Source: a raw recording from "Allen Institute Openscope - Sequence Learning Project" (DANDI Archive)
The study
Head-fixed mice passively watch three 2 s greyscale natural clips (A, B, C) while two-photon imaging covers four visual cortical areas at two depths each. Random-order sessions come before and after training on a fixed A-B-C sequence, to ask whether neurons come to predict it.

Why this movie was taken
It is one excerpt of many, not chosen for its content, from a random-order session with no earlier training on record. Awake female mouse 686385, 157 days, Cux2-CreERT2;Camk2a-tTA;Ai93: GCaMP6f in upper-layer excitatory neurons brightens when a cell fires. Posteromedial visual cortex (PM), 275 µm deep, 38 min into the session. Left: fluorescence, fixed contrast. Right: dF/F against each pixel's median in this clip, black 0% to white +62%; steady brightness is therefore removed. Flickering speckle is noise. 142 frames, about 0.42 s apart, 0 to 59.25 s; 4 raw frames averaged each, so fast events are blurred. Pixel 1.21 µm; motion-corrected, smoothed, possibly rotated or mirrored. Onsets (s): A 6.8, 12.8, 28.8, 30.8, 46.8, 54.9; B 2.8, 10.8, 16.8, 18.8, 20.8, 24.8, 32.8, 38.8, 40.8, 42.8, 44.8; C 8.8, 26.8, 50.8, 52.9, 56.9; grey -1.2, 0.8, 4.8, 14.8, 22.8, 34.8, 36.8, 48.8, 58.9. Wheel speed 0 throughout.

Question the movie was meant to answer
Which cells, if any, change brightness, when, and is there any relation to the clips or grey screen?

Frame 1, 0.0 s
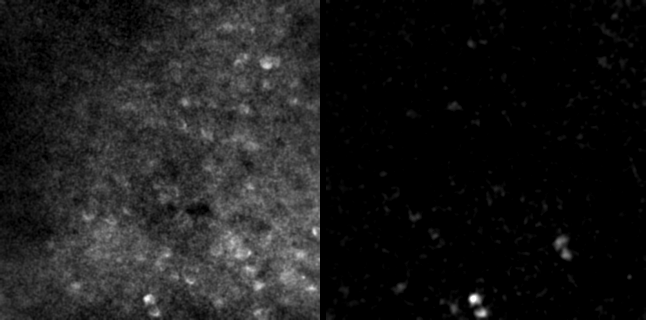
This field holds upper-layer excitatory neurons of PM, a higher visual area that receives much of its drive from primary visual cortex. When one of these neurons fires, calcium enters through voltage-gated channels and binds GCaMP6f, so the soma brightens quickly and then fades over several hundred milliseconds as calcium is cleared. The fluorescence image shows scattered somata, some ring-like because the indicator is largely kept out of the nucleus, within a haze of dendrites and axons; the dark gaps near the centre are probably blood vessels. The experiment asks whether such cells respond to particular clips and, after training, come to predict them. Here the order is random and no training is on record, so this is a baseline.

The screen has been grey for 1.2 s and the mouse is not running, and most of the population is near its own median. The exceptions are two neighbouring somata near the field's lower edge, strongly elevated, and a weaker adjacent pair to one side of them. These cells have probably fired within the last second or so, either spontaneously or in response to the switch to grey; one frame cannot separate these. Silent cells in dF/F may still be steadily active.

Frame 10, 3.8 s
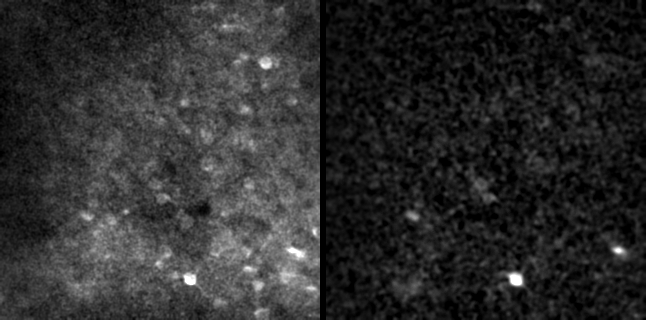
Activity has passed from one small set of neurons to another as the screen changed from grey to clip B. During unbroken grey, the lower-edge pair faded within 0.8 s, while a soma on the opposite side from the weaker pair brightened strongly. It stayed intense from about 1.3 s until B began, longer than a single brief calcium transient, so it probably fired repeatedly. Two close neighbours joined it by 2.5 s. Grey had been on since before the clip started, so no new image triggered this firing; internal drive or a slow effect of the blank screen could each explain it.

B began at 2.8 s. By 3.4 s that cluster was fading, and two other somata, one near the lower edge and one toward the side, were brightening; the lower one was intense at 3.8 s. The faint dF/F background also rose across the field by about 5%, perhaps because visual input activated dendrites and axons in the neuropil. The timing fits a response to B, but one presentation cannot separate that from coincidence.

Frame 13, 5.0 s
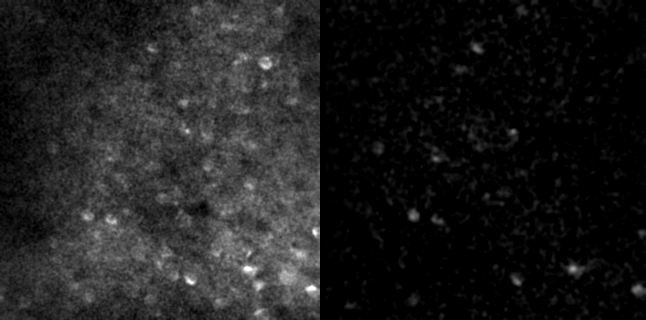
Different PM neurons fire at different points within clip B, and the population quiets around the return to grey. The side soma active at 3.8 s had lost about two thirds of its signal by 4.2 s, consistent with a brief burst. The lower-edge soma stayed intense through 4.2 s, so it probably fired repeatedly, and was fading by 4.6 s. By 4.2 s an upper soma and another at the side margin had joined it, both still bright at 4.6 s, while a weaker central one came and went. Two more lower somata rose by 4.6 s. Such staggering would be expected if cells prefer different moments of a changing scene, but ongoing activity could look the same.

By 5.0 s, just after grey began at 4.8 s, most of these cells were dim and the diffuse signal had dropped across the field. Loss of visual drive probably contributes, with residual glow reflecting calcium clearance. However, the diffuse signal was already falling by 4.6 s, so grey cannot explain the whole decline.

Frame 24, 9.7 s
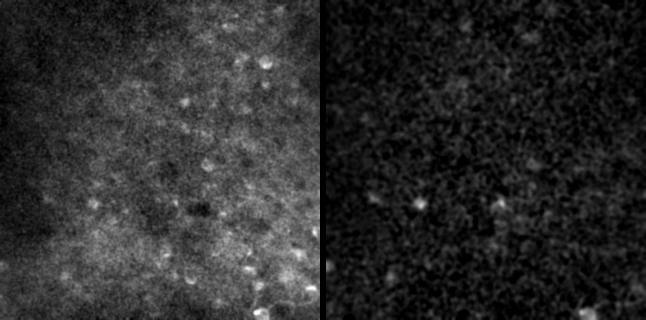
Grey screen does not silence this part of PM; it brings back neurons that fired in the previous grey. Two neighbouring somata that were bright at 2.5 s had faded during B, then rose again within about 0.7 s of grey's return at 4.8 s. Both were intense by 5.9 s and still elevated at 6.7 s, so they probably fired repeatedly while the image was unchanged. A preference for the blank screen, a delayed response to B's offset or internal drive could explain this. A broader, blurred source, perhaps a cell slightly out of focus, had joined them by 6.7 s, just before clip A.

After A began at 6.8 s, all three had lost most of their signal by 7.6 s, and different cells took over in turn: an upper soma was already intense at 7.1 s and a more central one peaked at 8.4 s, both largely faded by 8.8 s. Nearly 1 s into C, at 9.7 s, two other somata close to earlier active cells were bright, along with one at the lower edge.

The diffuse signal stayed low in grey and rose during A and C, as it had in B. This strengthens the case for visually driven neuropil, although screen light could add to it.

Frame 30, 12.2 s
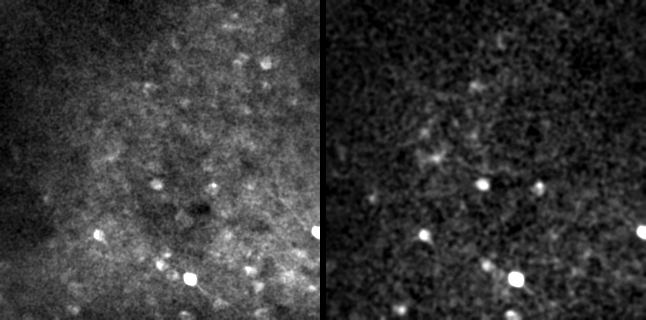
Clip B now recruits a sparse sequence of neurons that partly matches its first showing, the best hint so far of stimulus-linked firing. By 11.8 s two lower somata had risen, and at 12.2 s, 1.4 s into B, one was intense, with a thin process, probably a dendrite, visible beside it. A side-margin soma was equally intense and a central one bright. These three cells were active at the same delay in the first B, so they probably respond to a moment in the clip. Two presentations still cannot exclude chance.

The opening of B did not repeat. The cell that brightened about 0.5 s in, and was fading by 12.2 s, lies across the field from the first B's early cell, which now stayed weak.

Tuning need not be exclusive: a central soma fired late in C, faded and brightened again in B. A cell nearby peaked at 10.9 s, too soon after the switch to be confidently assigned to B.

The diffuse signal fell by 10.1 s with C still playing, stayed low into B and rose strongly at 12.2 s, so neuropil activity probably follows particular moments in a clip, rather than simply whether one is showing.

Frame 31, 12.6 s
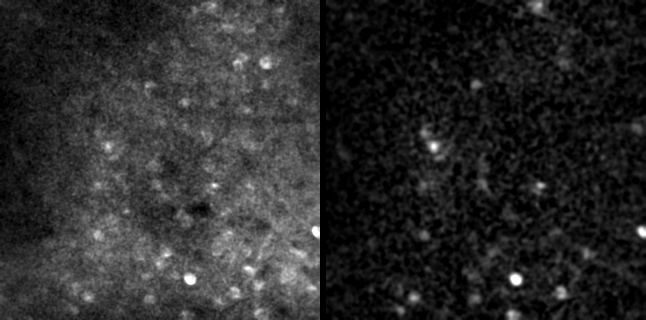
Late in clip B, PM's activity is passing to another set of cells, only some of which were active late in B's first showing. At 12.6 s, 1.8 s into the clip, the side-margin cell and the intense lower soma persist, as they did at this delay before. A soma beside a patch that was diffusely bright at 12.2 s becomes bright, and the same cell was active at 4.6 s, also 1.8 s into B. By contrast, the soma now brightening at the upper edge is not the upper one that fired in the first B, and the two newly active lower somata also differ. Part of the sequence therefore follows the clip, while other members change between showings.

The diffuse signal drops by half before grey or a new clip begins, so its fall probably tracks the scene's content. A central soma and a lower-side one lose most of their signal within 0.4 s, as expected if firing stops and calcium is cleared. The intense lower soma is smaller and its process no longer visible, so its calcium is probably falling too.

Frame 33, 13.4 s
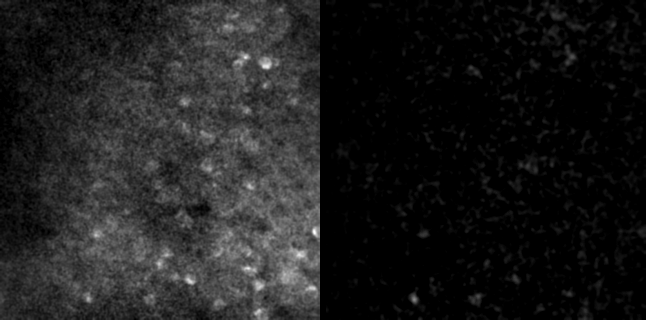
PM falls into a population-wide lull as clip B gives way to A at 12.8 s. By 13.0 s the upper-edge and side-margin somata are near their medians and the intense lower soma is well down, so their firing has probably stopped. Two side somata low in the field are now the brightest, with a weaker elongated source above them. One of these low cells was already intense at 12.2 s and the other was raised by 12.6 s, so their firing began late in B and was not triggered by A.

By 13.4 s, 0.6 s into A, almost no soma stands out and the diffuse signal has sunk, with much of the field at or below its median. The static anatomy keeps its position and sharpness, which makes tissue movement an unlikely cause. Reduced visual drive to the neuropil or inhibition after the scene change could each silence so many cells together. The first A was less quiet at this stage, because an upper soma fired early in it, so the lull is not yet a fixed feature of A.

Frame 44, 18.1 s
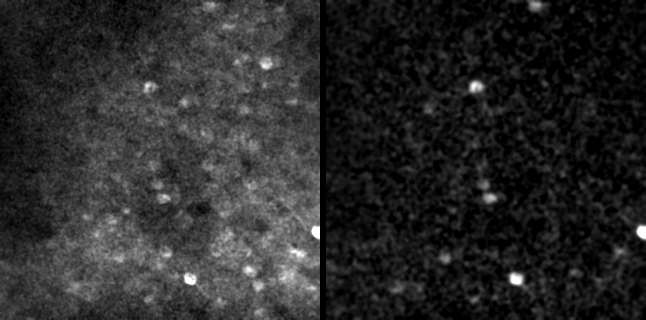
PM's clip B ensemble has returned for a third time, now strong evidence of stimulus-locked firing. At 18.1 s, 1.3 s into B, the lower soma and side-margin cell are intense, at nearly the delay seen in both earlier Bs, and the upper-edge cell of the second B is bright. A different early set preceded them: at 17.6 s a central soma was intense, and the side cell that opened the first B fired again. Because B followed grey twice and C once, this core does not seem to need one particular preceding image. An upper soma also joins.

Clip A gave much less. Two cells flared at 13.9 s, 1.1 s in; one had fired late in the first B and the other around the last switch from C to B. By 14.3 s the field was almost silent.

In grey, the same neighbouring pair that fired in the two earlier greys came back. One was intense by 15.1 s, only 0.3 s after grey began, and its neighbour had joined by 15.5 s. Both dimmed at 16.4 s, were intense again by 16.8 s as grey ended, and faded through B. The whole field dipped alongside without tissue shift, so a shared pause in activity is likely. Three greys out of three make a grey-linked response likely for this pair.

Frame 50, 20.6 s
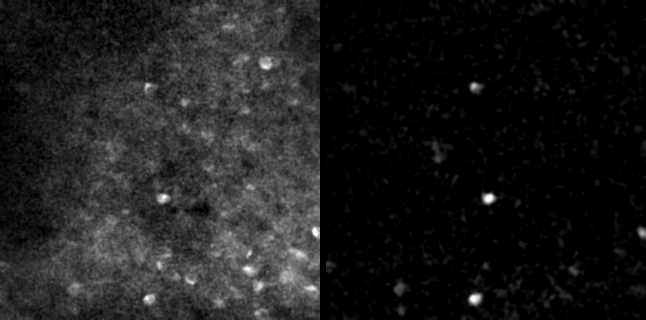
Clip B, now shown twice in a row, recruits only part of its earlier ensemble. The margin cell and the upper soma faded around the switch at 18.8 s and brightened again at 20.2 s, 1.4 s into the repeat, near their delay in the previous B. The central soma and the side cell that opened the previous B also returned, bright by 19.3 to 19.8 s; the central one stayed intense through 20.6 s, so it probably fired repeatedly this time. The lower cell, strong in all three earlier Bs, did not rise at its usual delay, and the upper-edge cell was weak. Adaptation to back-to-back B could explain this, but trial-to-trial variability could too. The diffuse signal again sinks late in B, by 20.6 s, when a soma near the lower edge peaks.

At 18.9 s, calcium filled a long branching process running through a compact bright spot; by 19.3 s only the spot remained. The process is probably a dendrite lying in the imaging plane, lit by back-propagating spikes or a local dendritic event. The spot was already faintly raised at 18.5 s, so the new B probably did not trigger it.

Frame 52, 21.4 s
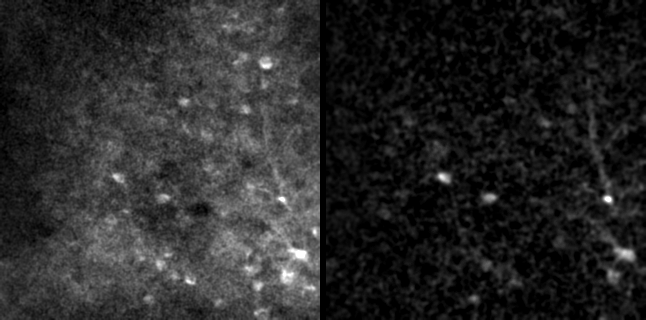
PM swaps its active neurons again as clip B starts for a third consecutive time at 20.8 s. The upper, near-edge lower and margin somata, all bright at the end of the previous B, lose most of their signal by 21.4 s; the central soma fades too but remains elevated, consistent with reduced firing and calcium clearance. The upper soma had largely faded by 21.0 s, so its firing probably stopped before this B could have acted.

By 0.6 s into the clip, a soma near the central one is newly bright and a group of low side somata is rising, one with a tapered process that is probably its dendrite. This group includes the cell that fired early in the first and the two preceding Bs, which supports its link to the clip's opening. Calcium also fills a long thin process ending in a compact spot, faint at 21.0 s and clear at 21.4 s. It lies some 75 µm from the spot of the branching process seen at 18.9 s and runs in another direction, so it is a different dendrite or a different part of a larger arbor. The diffuse signal recovers, as it did 0.6 s into the first B.

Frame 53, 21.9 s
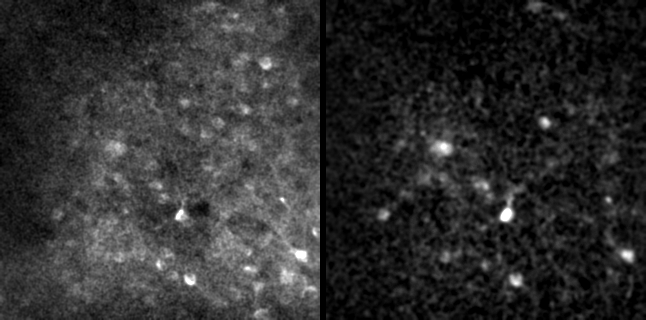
As clip B continues, PM hands its firing to yet another set of neurons, and part of B's usual core is coming back. By 21.9 s, 1.1 s into B, the lower soma that fired in the first three Bs and failed in the last is brightening again near its usual delay, with a central soma above it that also fired in the earlier Bs. One missed showing followed by a return is easier to explain by trial-to-trial variability than by steadily deepening adaptation.

A central soma next to the dark gap, near its median at 21.4 s, has become intense, and calcium fills a short process rising from it, probably a proximal dendrite invaded by back-propagating spikes. So steep a rise within 0.4 s suggests a burst. A broader source, an upper soma and a weaker one to the side also brighten, while the two central somata bright at 21.4 s fade, one strongly and one by about a third. One side soma stays bright, so it probably kept firing.

The long process has faded to a dim spot, consistent with a brief dendritic event. Only faint signal appears at the upper edge, and the margin cell is silent.

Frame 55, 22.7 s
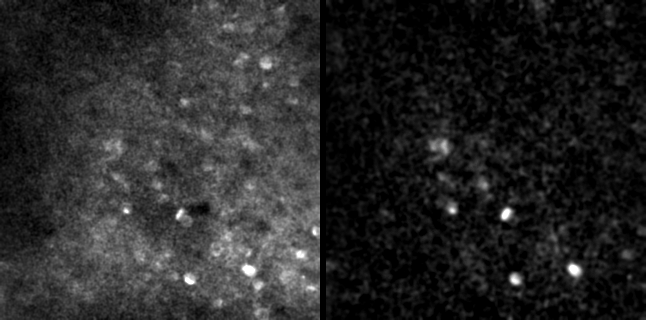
Late in this third consecutive B, PM keeps its firing in a few neurons while others respond only briefly. B's core lower cell is intense at 22.3 s, 1.5 s into the clip, and still bright at 22.7 s, so it has returned on schedule after missing the previous showing. A lower-side soma, near its median at 21.9 s, is intense at both times too, and the cell beside the dark gap stays bright, so all three probably fired repeatedly. By contrast, a central soma that fired in earlier Bs and an elongated source nearer the side flare at 22.3 s and lose much of their signal by 22.7 s, as another soma rises.

The process above the gap cell is dim by 22.3 s while its soma stays bright, as expected because thin dendrites usually clear calcium faster.

B's margin cell, intense in all four earlier Bs, barely rises this time, and the upper-edge cell is weak. Because the lower cell failed in one showing and the margin cell in the next, the members of this ensemble vary independently, which a shared decline from adaptation does not explain. The diffuse signal sinks by 22.7 s, just before grey, as in earlier Bs, supporting a link to scene content.

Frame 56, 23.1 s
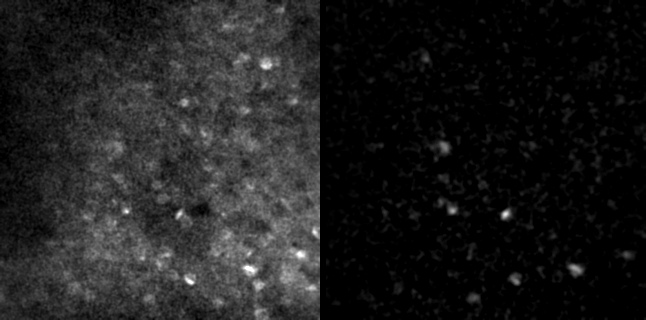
PM falls quiet as the screen turns grey at 22.8 s, with its active neurons dimming together instead of handing over to another strong set. By 23.1 s the two intense lower somata have lost much of their signal. The cell beside the dark gap has dimmed too but remains the brightest, so it either fired slightly later or began with more calcium. A side soma and the source above it also fade but stay visible. This speed fits GCaMP6f decay after firing stops or slows, so the remaining glow need not mean new spikes in grey.

The diffuse signal sinks further, continuing a fall that began before grey, so loss of the image can explain only part of it. The static anatomy is unchanged, so this shared drop is probably a real decline in activity.

Only faint signals appear elsewhere, one near the lower edge and one higher up, too weak and too early to call responses to grey. The pair that fired in the earlier greys has not yet risen.

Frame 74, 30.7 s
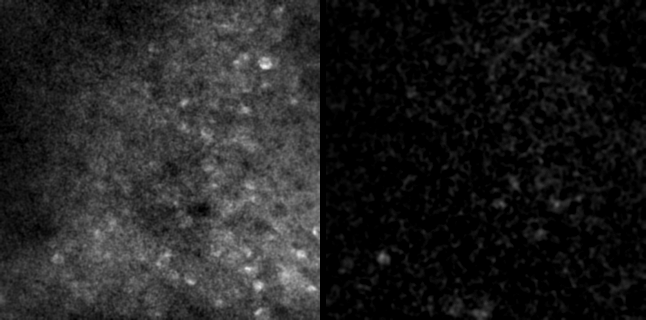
PM moves from the familiar grey burst, through B's ensemble, to sparse firing in C and A. By 24.4 s, 1.6 s into grey, the same two neighbouring somata that fired in the three earlier greys are intense while nearly everything else is dim. They stay bright into the start of B and are weak by 25.6 s. The same cells returning in each grey make a response to the blank screen or a clip's offset more plausible than purely spontaneous firing, although the delay varies from 0.3 to 1.6 s.

In B, a broad source brightens, and at 26.1 s, 1.3 s in, the core lower cell is intense again at its usual delay, with the central soma that often joins it. The cell beside the dark gap follows at 26.5 s, but the margin cell stays silent, so the ensemble is again incomplete.

In C, a soma just above the gap cell is intense at 27.7 s, 0.9 s in, and the same cell was active 0.9 s into the previous C, the first hint of C-locked timing. In A, a more lateral soma peaks at 29.8 s, 1.0 s in, as it did 1.1 s into the previous A. Most cells are near their medians by 30.7 s.

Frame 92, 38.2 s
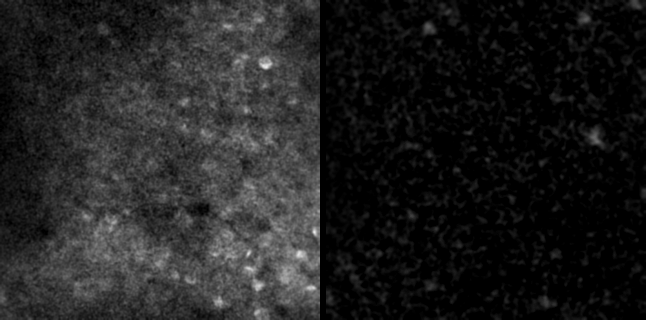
PM shifts from sparse firing in clip A to a stronger group in B, then to the recurring local burst in grey. At 31.9 s, 1.1 s into A, a soma at the upper edge is intense and a central one weakly active; by 33.2 s, early in B, both have largely faded. At 33.6 s, 0.8 s into B, a lower soma beside the core lower cell is bright and the core cell itself rises only weakly. By 34.5 s, 1.7 s in, an upper soma is intense, the edge cell from A is active again and the margin cell rises modestly. This is another partial B ensemble, weaker than before. The edge cell was silent in earlier Bs, so it does not belong to the core and shows no exclusive tuning to either clip.

Grey leaves only weak sources by 35.7 s, yet at 37.0 s the same pair that fired in every earlier grey is active, one cell intensely, and both are nearly gone within about 0.4 s. The burst came 2.2 s after B ended, later than most before, so the pair follows the blank screen without a fixed delay; the brevity suggests fewer spikes. The diffuse signal is low through most of grey but rises briefly at 38.2 s without a clip, so network state as well as visual drive shapes it.

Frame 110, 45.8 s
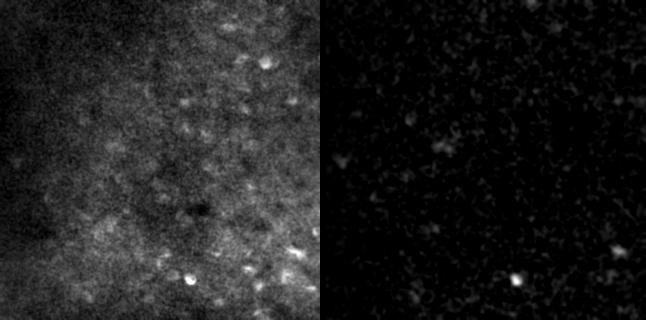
PM's clip B ensemble returns during a run of four Bs, so back-to-back repetition does not reliably silence it. In the first B, two upper cells fire early and fade by 40.8 s; the margin cell then rises at 40.3 s, 1.5 s in, but the lower cell does not. At 42.0 s, 1.2 s into the second B, the lower soma, its neighbour and the margin cell are all intense, and all are much dimmer at 43.3 s, 0.5 s into the third. By 44.1 s, 1.3 s in, the lower soma is intense again, now with two cells at the upper edge, one of them active in earlier Bs, while the margin cell is only weak. At 45.8 s, 1.0 s into the fourth B, the lower soma is still bright beside few others.

The lower cell thus fires in three of the four and at a consistent delay, which fits firing tied to a moment within B. Its strength and its partners change from showing to showing without a steady decline, so trial-to-trial variability, perhaps from changing brain state, explains the gaps better than adaptation. In primary visual cortex, responses to repeated movies likewise come as brief episodes with precise timing and changing strength [PMC8397750]. The diffuse signal peaks at 44.1 s.

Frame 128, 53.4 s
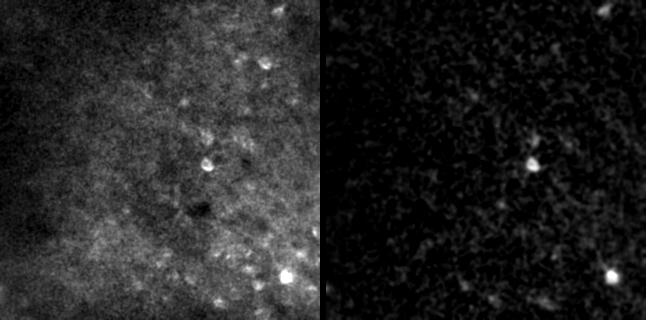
PM passes from sparse firing in clip A to a strong local burst in grey, then to a different sparse group in C. The margin cell fires at 46.2 s, late in the last B. At 47.1 s, 0.3 s into A, B's lower soma is near its median and an upper-side soma is intense, perhaps from late B. A central soma then peaks at 47.9 s, 1.1 s into A, where it had also fired weakly in the third A. By 48.3 s almost every cell and the diffuse signal are low, as at this delay in the second A; the static anatomy has not shifted, so the quiet is probably real.

At 49.6 s, 0.8 s into grey, the same neighbouring pair is intense, as in each of the five earlier grey stretches. Calcium also marks thin processes near one of them, probably dendrites invaded by back-propagating spikes. Both remain bright, but dimmer, at 50.8 s, which suggests repeated firing, and they are quiet by 52.1 s in C. So regular a return makes a grey-linked response with variable delay likely.

In C, the soma above the dark gap rises modestly at 51.7 s, 0.9 s in, its delay in both earlier Cs. By 53.4 s, 0.5 s into the second C, a central soma and a lower-side one are intense; the lower-side cell was already rising at the switch.

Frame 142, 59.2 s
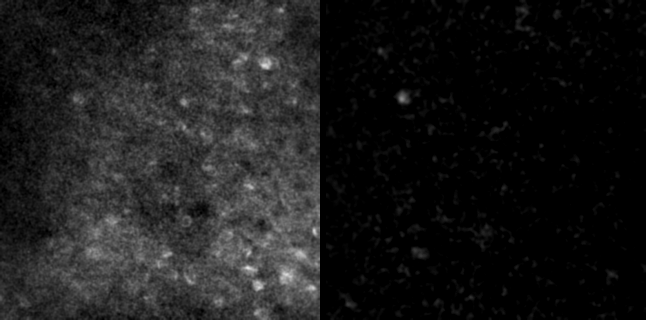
PM goes quiet through clip A, then activates a few neurons during clip C. The central and lower-side somata that were intense at 53.4 s had lost nearly all their signal by 54.2 s, as expected if firing stopped and calcium was cleared. By 56.3 s, 1.4 s into A, almost no cell stands out and the diffuse signal is very low. Similar lulls came about 1.5 s into the second and fifth A, while the anatomy stayed in place, so this part of A probably drives these neurons weakly or suppresses them.

A small upper cluster and the diffuse signal are raised at 57.1 s, only 0.2 s into C, too early to assign firmly to it. At 58.4 s, 1.5 s into C, a lower soma is intense; the same site was weakly active late in the previous C. It had also fired late in a B, so it is not exclusive to C. The cell above the dark gap, active 0.9 s into three earlier Cs, is only faint in these last two, so C's responses vary in strength as B's do.

By 59.2 s, 0.3 s into grey, the lower cell is dim and a distant soma is moderately active, perhaps from late C. The recording ends too early to test for another grey burst.

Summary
Upper-layer excitatory neurons of PM fire sparsely and in turn; each burst lets in calcium that GCaMP6f reports, then fades within about a second as calcium is cleared. Much of this firing follows the screen. One neighbouring pair bursts in all six stretches of grey long enough to test (from 0.8, 5.5, 15.1, 24.4, 37.0 and 49.6 s), and its bursts never begin during a clip. In B, brief early cells give way to a core. Its lower soma fires about 1.0 to 1.5 s in (4.2, 12.2, 18.1, 22.3, 26.1, 42.0, 44.1, 45.8 s), weakly at 33.6 s, and misses two of the eleven Bs. A margin cell appears in nine, not always the same nine. Such independent gaps, including returns within runs of B, fit trial-to-trial variability better than adaptation. A and C recruit fewer cells. The diffuse signal, probably neuropil, is lowest in grey and highest 1 to 1.5 s into B. Wheel speed is zero, so running does not explain these changes, though arousal could.

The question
Yes: many cells brighten and fade, and several are related to the clips or grey. B is the clearest clip relation: in A and C, at B's usual delays, the lower and margin somata never exceed about 10% dF/F, against 60% or more in their best Bs. The grey pair is the clearest single relation; both cells are dim or fading during clips. Its delay after a clip ends varies from about 0.3 to 2.2 s. C drives one cell above the dark gap 0.9 s in (9.7, 27.7, 51.7 s), but only faintly in the last two Cs. A is often quiet about 1.5 s in (14.3, 48.3, 56.3 s), with single cells firing near 1 s (13.9, 29.8, 47.9 s). The tissue stays in register, so movement does not explain these patterns. Eleven Bs against six As and five Cs still limit the comparison, and prediction cannot be tested in random order.

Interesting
1. The grey pair. In another recording of the same field in this mouse four days later, after training, the same two sites were again active mainly in grey. They could prefer a uniform screen, respond to clip offset, or be released from suppression by the clips. I am confident that the same cells recur here, but not of the cause. Longer greys, and greys of different luminance, would separate offset from sustained drive; pupil size would test arousal.

2. Reliable timing, unreliable strength. The lower and margin cells fail in different Bs, so the core is not switched on or off as one unit. In primary visual cortex, movie responses are also brief episodes, precise in time but variable in strength [PMC8397750], and most neurons in visual areas including AM-PM prefer particular movie segments [PMC10619982]. Many repeats with pupil and eye tracking would show whether gaze or arousal sets the strength.

3. Two processes fill with calcium, at 18.9 s and 21.4 s. Their bright spots lie about 75 µm apart and their branches run differently, so they are not the same event repeating. Each could be back-propagating spikes or a local dendritic event. I am confident of the calcium rise, not its origin. Fast multiplane imaging of soma and dendrite would show which rises first.

